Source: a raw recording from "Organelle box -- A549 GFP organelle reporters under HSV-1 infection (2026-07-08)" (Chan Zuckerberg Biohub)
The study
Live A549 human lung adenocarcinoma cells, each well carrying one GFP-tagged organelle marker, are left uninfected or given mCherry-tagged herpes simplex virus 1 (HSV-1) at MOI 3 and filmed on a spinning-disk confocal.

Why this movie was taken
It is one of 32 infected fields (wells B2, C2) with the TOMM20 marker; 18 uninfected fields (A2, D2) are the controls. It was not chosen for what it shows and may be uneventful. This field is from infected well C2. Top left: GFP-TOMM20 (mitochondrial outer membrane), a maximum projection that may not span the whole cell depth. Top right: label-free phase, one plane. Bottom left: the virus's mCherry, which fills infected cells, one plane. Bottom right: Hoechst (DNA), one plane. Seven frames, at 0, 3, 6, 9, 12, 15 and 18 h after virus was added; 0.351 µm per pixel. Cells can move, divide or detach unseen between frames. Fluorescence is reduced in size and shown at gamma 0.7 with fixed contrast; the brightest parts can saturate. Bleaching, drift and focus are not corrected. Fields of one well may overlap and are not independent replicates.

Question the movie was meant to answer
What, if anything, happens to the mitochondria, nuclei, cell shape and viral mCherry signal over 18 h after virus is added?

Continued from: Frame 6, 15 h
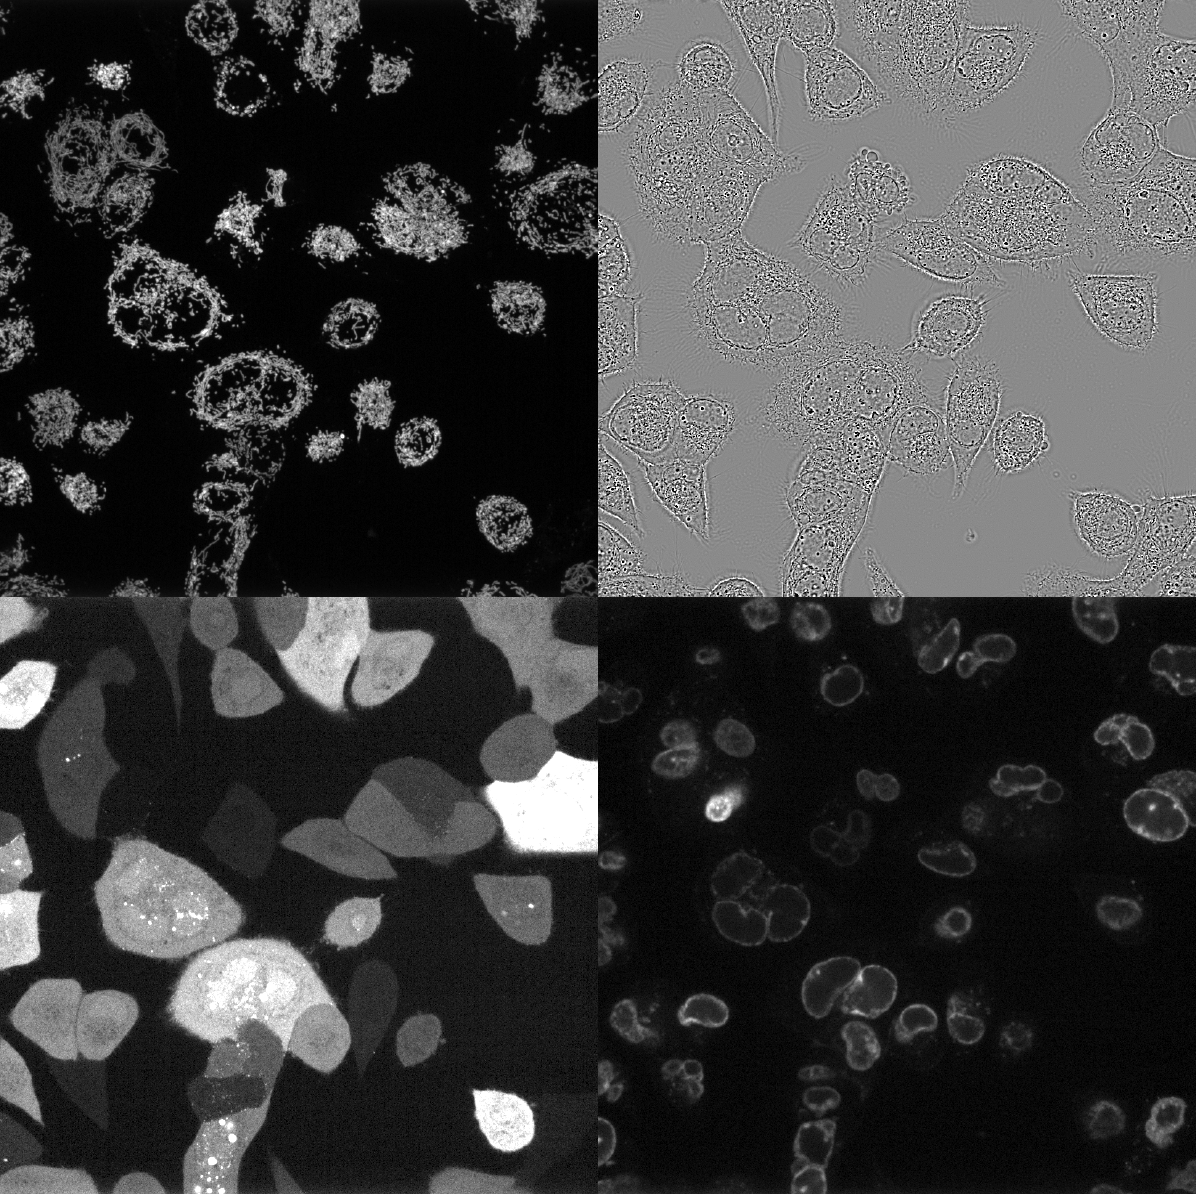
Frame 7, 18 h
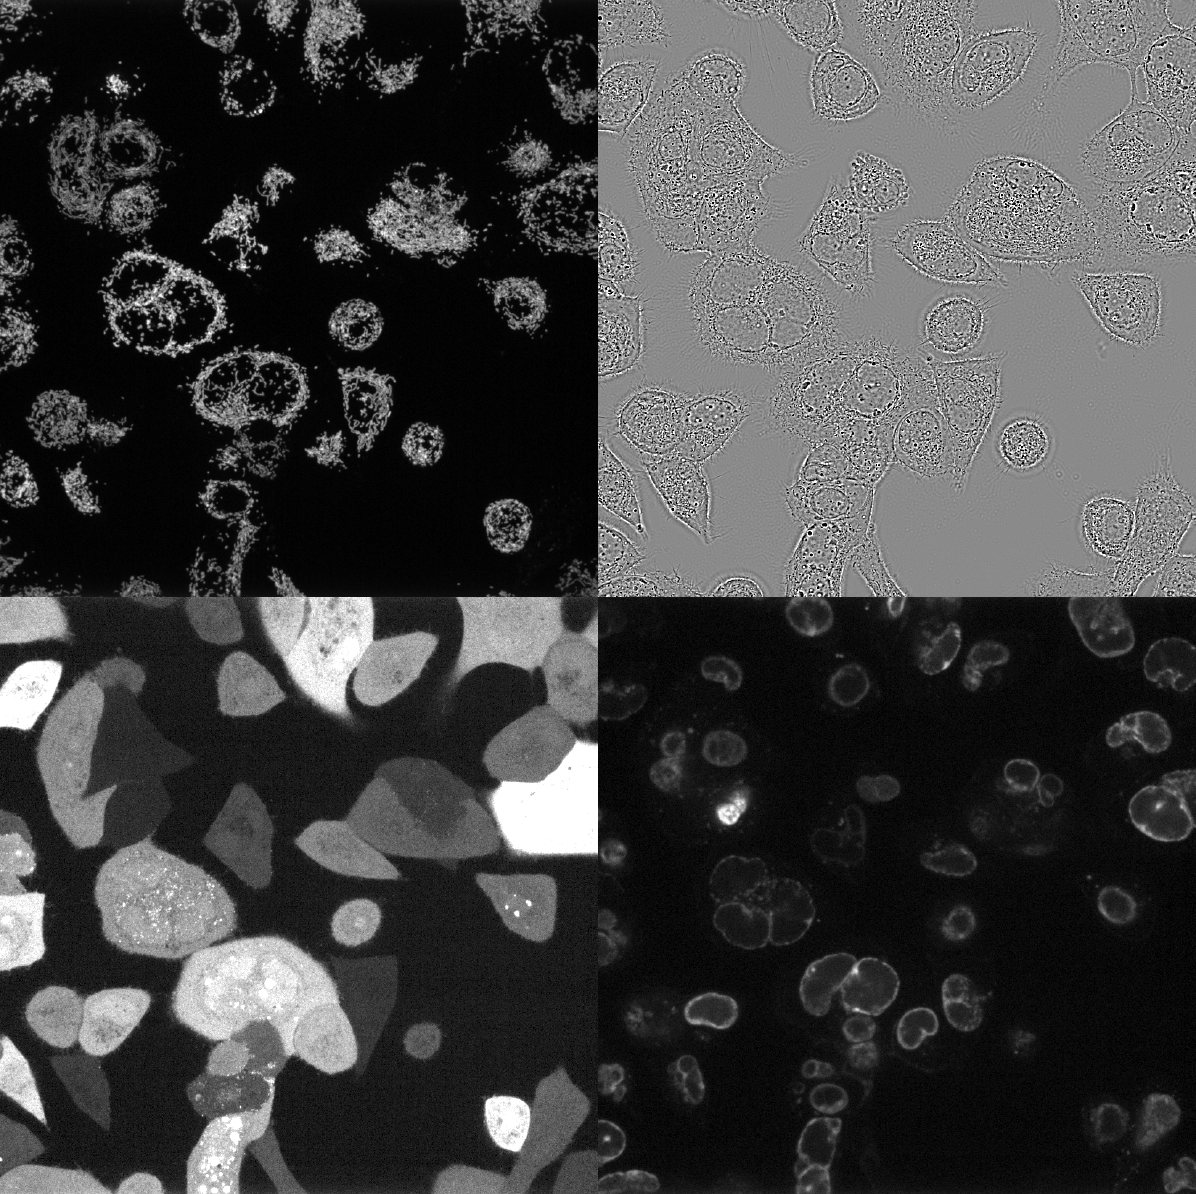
Viral expression has reached nearly every cell; one small blebbed cell near the centre is still at background. In the upper-left group, the two-nucleus cell that was weakly positive at 15 h has brightened markedly and equally over both nuclei, and two neighbours are now faintly positive; the weak central cell has also risen. Mitochondria in this group no longer follow one sequence. The strongly positive fused pair keeps moderate threads, but a neighbour that had long filaments at 15 h has shortened them to about a third while only faintly positive. Fragmentation can therefore lag visible mCherry or accompany its first appearance. The group's compact nucleus is smaller again, bright and clumped, favouring chromatin condensation and possible death over tilt, though its cell remains attached and short mitochondria still encircle it.

The trinucleate mass shows no further mCherry increase, but its large puncta have largely given way to many smaller, dispersed ones, through redistribution, break-up or focus. Its mitochondria now outline the swollen nuclei, consistent with displacement by them. Two small positive cells have rounded up, probably through weakened adhesion, while a weakly positive spindle cell has spread and opened its mitochondrial network. Touching cells mostly keep sharp mCherry boundaries, and there is no widespread lysis or detachment by 18 h. Uninfected fields at this time are nearly confluent, with textured oval or lobed nuclei and no chromatin rims, so contraction and chromatin displacement are tied to infection.

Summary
HSV-1 uses the nucleus to transcribe and copy its DNA, while mitochondria balance fusion, fission and transport. Before any mCherry appeared, mitochondria in these A549 cells lengthened from crowded rods toward threads by 3 h, and they were longest at 6 h. At 6 h weak viral expression appeared in a few cells, many cells including negative ones had contracted, and one probably entered mitosis. By 9 h over half the cells were positive at very different levels, some nuclei had Hoechst-poor interiors with chromatin at the rim, and mitochondria were fragmenting in several positive cells. From 12 to 18 h expression rose and reached nearly every cell. Nuclei in many positive cells became rounder or larger with thin rims, as growing replication compartments would produce. Shortened mitochondria then lined the swollen nuclei, probably displaced by swelling and cytoskeletal change. At three places neighbouring cells probably fused. Cells contracted and re-spread without widespread detachment, so this field probably captures productive infection before general lysis.

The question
Largely answered. Viral mCherry is absent at 0 to 3 h, detectable in about 5 of 43 nuclei at 6 h, about 25 of 43 at 9 h and 40 of 41 at 18 h. It stays at background in three uninfected fields. Mitochondria respond in two phases: mean strand length rises by over a third by 6 h in this and two other infected fields but not in uninfected ones, then falls to or below its starting value by 18 h. Strands also end short in uninfected fields, so the clearest infection effect is the rise and steep fall, not the final length. Single cells differ: some keep threads well after mCherry appears, others fragment when it is barely detectable. Chromatin moves to the rim in many positive cells and enlarges some nuclei, as known for HSV-1 (PMC6832731); uninfected nuclei do not do this. Cells cover about 93% of the field at 3 h and 75% at 15 h, while uninfected fields fill to 98 to 100% by 18 h, so contraction belongs to infection even though it begins in mCherry-negative cells and single cells can re-spread. Few wells were compared, and virus cannot be separated from other inoculum components. TOMM20 reports arrangement, not membrane potential or respiration; Hoechst also dims in uninfected fields, so part of that loss is bleaching or dilution.

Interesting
1. Neighbouring cells probably fused in three places: the granule-rich cell by 6 h, the trinucleate mass by 9 h and an upper-left pair by 15 h. In each, separate mitochondrial networks were followed by one evenly mCherry-filled outline around two or three nuclei; in the granule-rich cell TOMM20 brightness then evened out. Confidence is moderate, since fusion itself was not seen and is uncommon in HSV-1 infection (PMC5962101). Membrane labelling, minute-scale imaging and blocking viral glycoprotein B could test this.

2. A cell in the upper-left group, barely positive at 15 h and faint at 18 h, has a compact, bright nucleus and mitochondria that fragmented between 12 and 15 h, though it stays attached. This could be early death, abortive infection or abnormal mitosis. Confidence is high for condensation, low for cause. Caspase and phospho-histone H3 reporters, with an early viral protein stain, would separate these.

3. mCherry puncta lie both between and within nuclear outlines at 12 h, and by 18 h those in the trinucleate mass are more numerous and smaller. Lysosomal or autophagic retention, nuclear aggregates or viral assemblies could explain them. Confidence is moderate for the change, because it rests on one plane, and low for identity. LAMP1, LC3 and capsid co-labelling, or bafilomycin, could decide.

